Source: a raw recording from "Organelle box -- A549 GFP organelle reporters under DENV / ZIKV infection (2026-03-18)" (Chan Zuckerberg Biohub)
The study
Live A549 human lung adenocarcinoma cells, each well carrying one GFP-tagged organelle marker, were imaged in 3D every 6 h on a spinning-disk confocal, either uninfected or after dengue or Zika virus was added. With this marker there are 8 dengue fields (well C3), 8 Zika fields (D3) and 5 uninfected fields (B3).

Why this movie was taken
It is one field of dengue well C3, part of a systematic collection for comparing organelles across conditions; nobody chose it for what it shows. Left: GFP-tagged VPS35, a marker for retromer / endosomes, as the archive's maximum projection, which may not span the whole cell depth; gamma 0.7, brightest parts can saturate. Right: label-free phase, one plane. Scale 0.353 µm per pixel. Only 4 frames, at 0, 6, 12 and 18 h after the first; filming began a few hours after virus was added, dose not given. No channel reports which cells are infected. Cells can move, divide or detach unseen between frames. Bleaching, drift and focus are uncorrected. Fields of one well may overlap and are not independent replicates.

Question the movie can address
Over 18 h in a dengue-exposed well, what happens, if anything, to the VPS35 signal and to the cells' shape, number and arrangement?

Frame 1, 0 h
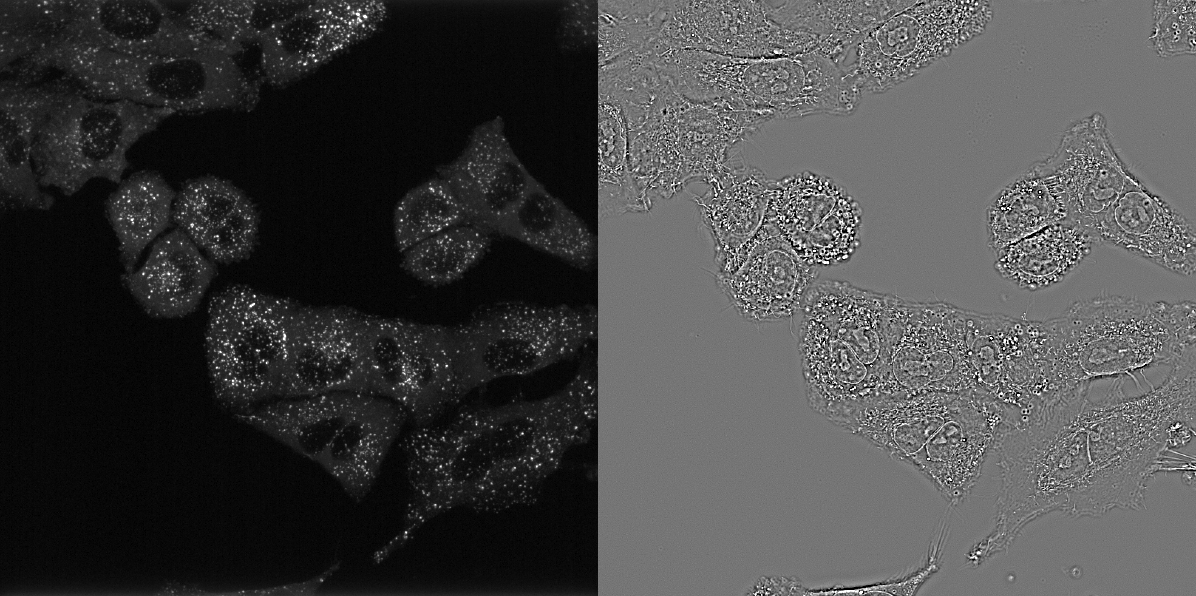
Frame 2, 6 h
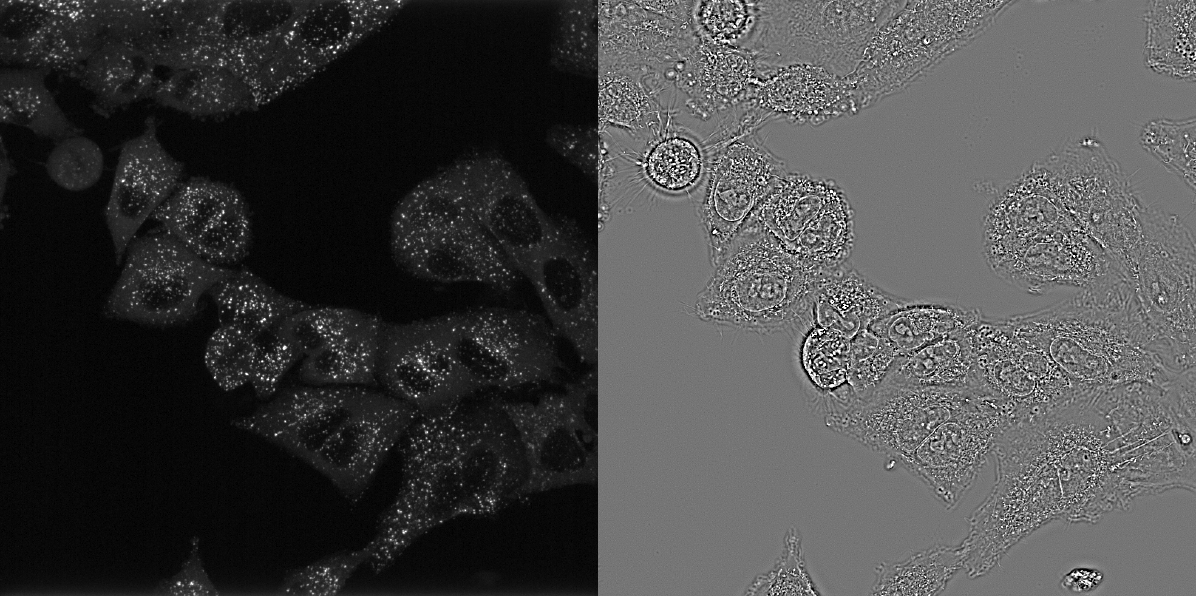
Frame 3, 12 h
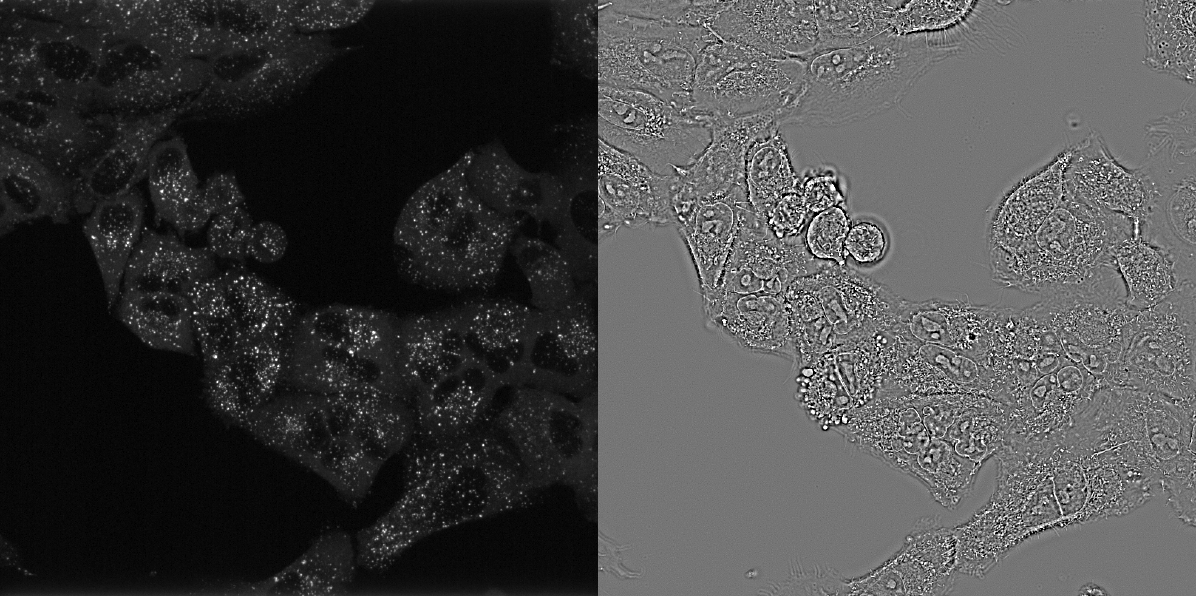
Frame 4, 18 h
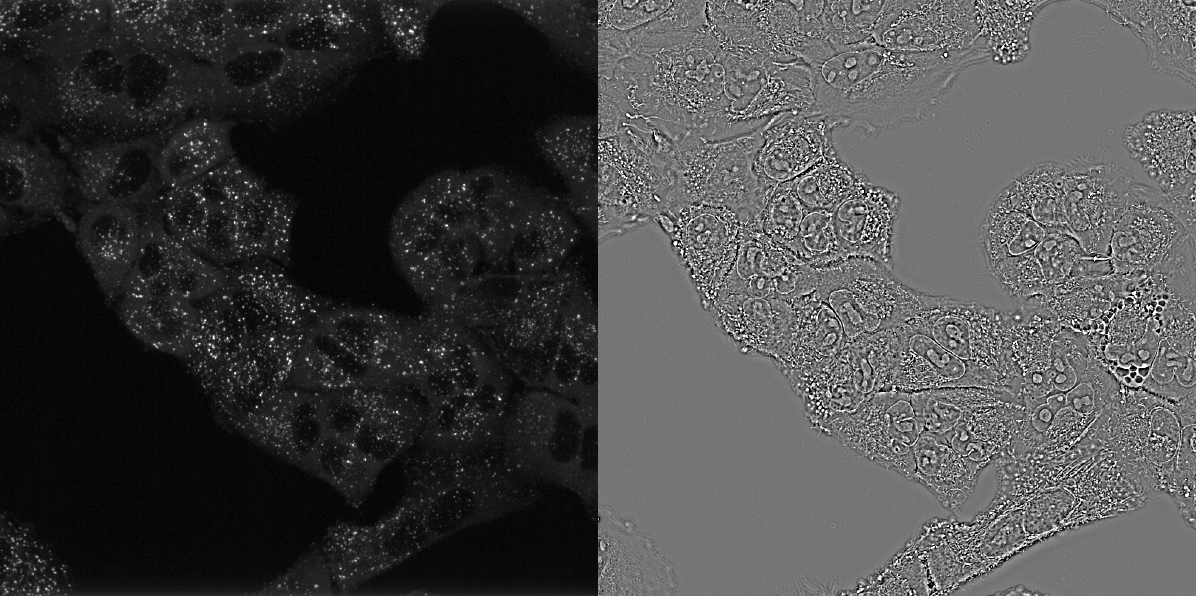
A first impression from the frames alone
A single cell is packed with round phase-dark bodies that VPS35 does not outline. Seen: at 18 h one cell holds many closely packed round bodies around a clearer centre. Its neighbours do not, and no cell shows this pattern earlier. At 12 h, cells in this neighbourhood had contracted and partly separated, with dark retracted edges, so vacuolation could follow that contraction, although identity across frames is not secure. Established knowledge: macropinosomes, swollen late endosomes, swollen ER and degenerating compartments can all look like this. Retromer coats only parts of some endosomes, so missing VPS35 rims do not exclude an endosomal origin. Inference: a massive, single-cell event within 6 h suggests a threshold-like failure of membrane or fluid balance. A viral cause is possible but untested.

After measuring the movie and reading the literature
One cell edged with clear, bubble-like compartments
In the last frame of a dengue-exposed field, one lung cell holds some thirty tiny bubble-like bodies that contain less of the fluorescent cell contents than their surroundings, but one cell in one frame cannot tell us whether the virus caused them or whether they lie inside the cell or in its seams with neighbours.

What could not be tested comes first. There is no focus series, organelle marker, lipid dye or infection stain, and no frame between 12 and 18 h. Cause, identity, exact location and timing are therefore open.

What is seen: at 18 h one A549 cell in a dengue-exposed well carries about 30 or more phase-dark bodies with bright walls, roughly 1-3 µm across. A separately exposed, overlapping field shows the same bodies, so they are not noise. This is 1 cell at 1 time point; 0 of 4 other fields showed a comparable cell on inspection.

Rarity is weaker in numbers than by eye. One detector setting gave this cell 10 against at most 5 elsewhere, but across five settings it ranked first by small margins and once tied with a Zika field. A looser detector missed it.

The description also needs correcting. Bodies appear in files along borders, with a foam at the lower pole, while the centre is granular cytoplasm holding VPS35 puncta. A hand-drawn outline gave a border bias (71% of bodies against 40% of area), but it almost disappears when the outline is widened slightly. One file runs out along a seam between neighbours.

The firmest measurement concerns contents. In 90% of 31 bodies diffuse GFP is lower than in the rim, median 26% lower; dark spots elsewhere in six fields average only 2-9% lower. The pooled contrast repeats in the second exposure. This argues against cytosol-filled blebs out of focus. Dense nucleoli are bright in the same image, so dark bodies suggest dilute fluid rather than lipid (inference). VPS35 puncta are not enriched at rims, but retromer covers only parts of some endosomes, and a maximum projection blurs rims, so no organelle is named or excluded.

I favour vacuoles within the cell (about 55%), because the lower foam lies inside a smooth wall. Fluid pockets between cells (about 25%) remain a serious rival; a focus artefact (10%) or lipid (7%) is less likely.

Contraction as a trigger is unsupported: the retracted cell at 12 h lies above the later site. A viral cause is untested. Two uninfected fields cannot show absence.

The record reports nothing like this and no paper was found. The nearest opened work is Zika vacuolization of human myoblasts, with related cases in Caco-2 cells, blood monocytes and neural progenitors. What remains new is a single unexplained example, of modest interest.

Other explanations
1. Fluid pockets between cells (microlumens, dilated clefts), about 25%. For: files along borders, wedges, one file leaving the cell, a beaded dark seam below. Against: multi-row foam inside the cell wall; border bias depends on the outline drawn. GFP level cannot decide: two bodies 0.018 and 0.026, nearby open hole 0.012, free gap 0.006, as a maximum projection mixes depths.
2. Focus-inverted blebs or reconstruction artefact, about 10%. For: phase is one plane, and dark discs sit beside a bright bleb in ZIKV_3. Against: bodies contain less GFP than their rims; nearby nucleoli have normal contrast.
3. Lipid droplets, about 7%. For: they exclude GFP. Against: expected phase-bright; a defocused droplet could look dark, so not excluded.
4. Camera noise or one-frame glitch, below 1%: same bodies in a separate exposure.
Separate question, viral cause: untested, no better than about 20%. For: flaviviruses vacuolate other cells. Against: one cell, no infection reporter, no independent repeat; the two uninfected fields are too few to show absence.

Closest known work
Nearest opened: PMC7508361, Zika-infected human myoblasts with strong, paraptosis-like vacuolization and ER changes at 48 h. Same: vacuoles in flavivirus-exposed human cells. Differs: Zika, muscle, confirmed infection. What is left as new here: only that one A549 cell in a dengue-exposed well shows GFP-poor bodies without VPS35 enrichment.
PMC5470047 (Monel 2017, Zika vacuolization): not in the open collection, known only through PMC7508361.
PMC4018392 (opened): tick-borne encephalitis virus vacuolates epithelial Caco-2 cells, ER dilated; other virus, 24-72 h.
PMC9555206 (opened): 88% of Zika-infected neural progenitors vacuole-positive; other cell type, most cells affected.
PMC8121593 (opened): dengue-exposed blood, 82.5% v 24.1% vacuolated mononuclear cells at 24 h, tied to TNF-alpha; same virus, other cell type, mock cells also vacuolate.
PMC10656516 (opened): fluid microlumens at membrane adhesions under osmotic stress; lipid vesicles, no virus.
PMC11581322 (abstract only): BK polyomavirus vacuolization.

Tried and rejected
Loose dark-blob detector: did not separate this cell from granular cytoplasm; a failed test of rarity. Strict detector ranks it first, but margins shrink or vanish at other settings, so its numbers are not proof of rarity. Border bias: vanishes nearly when the outline is widened 2-4 px. GFP deficit in the lower-pole foam alone in DENV_1: borderline (0.0057; 1.2% of shifts as high), partly cut by the edge. Whole-field focus or bleaching: median GFP falls 17% over four frames, phase contrast in cells is 40.4-43.2, so 18 h is no gross outlier. Projection, excerpting: the phase panel is a single reconstructed plane, so projection cannot have made the bodies, though defocus could invert contrast; the GFP maximum projection can dilute dark lumens and hide or add rims, so the true deficit and true VPS35 rims are unknown. Display clipping affects only 0.6% of phase pixels at each end. Six-hour sampling hides onset and duration. DENV_6 does not detectably overlap the main field (cross-correlation 0.012 v 0.416 for DENV_1).

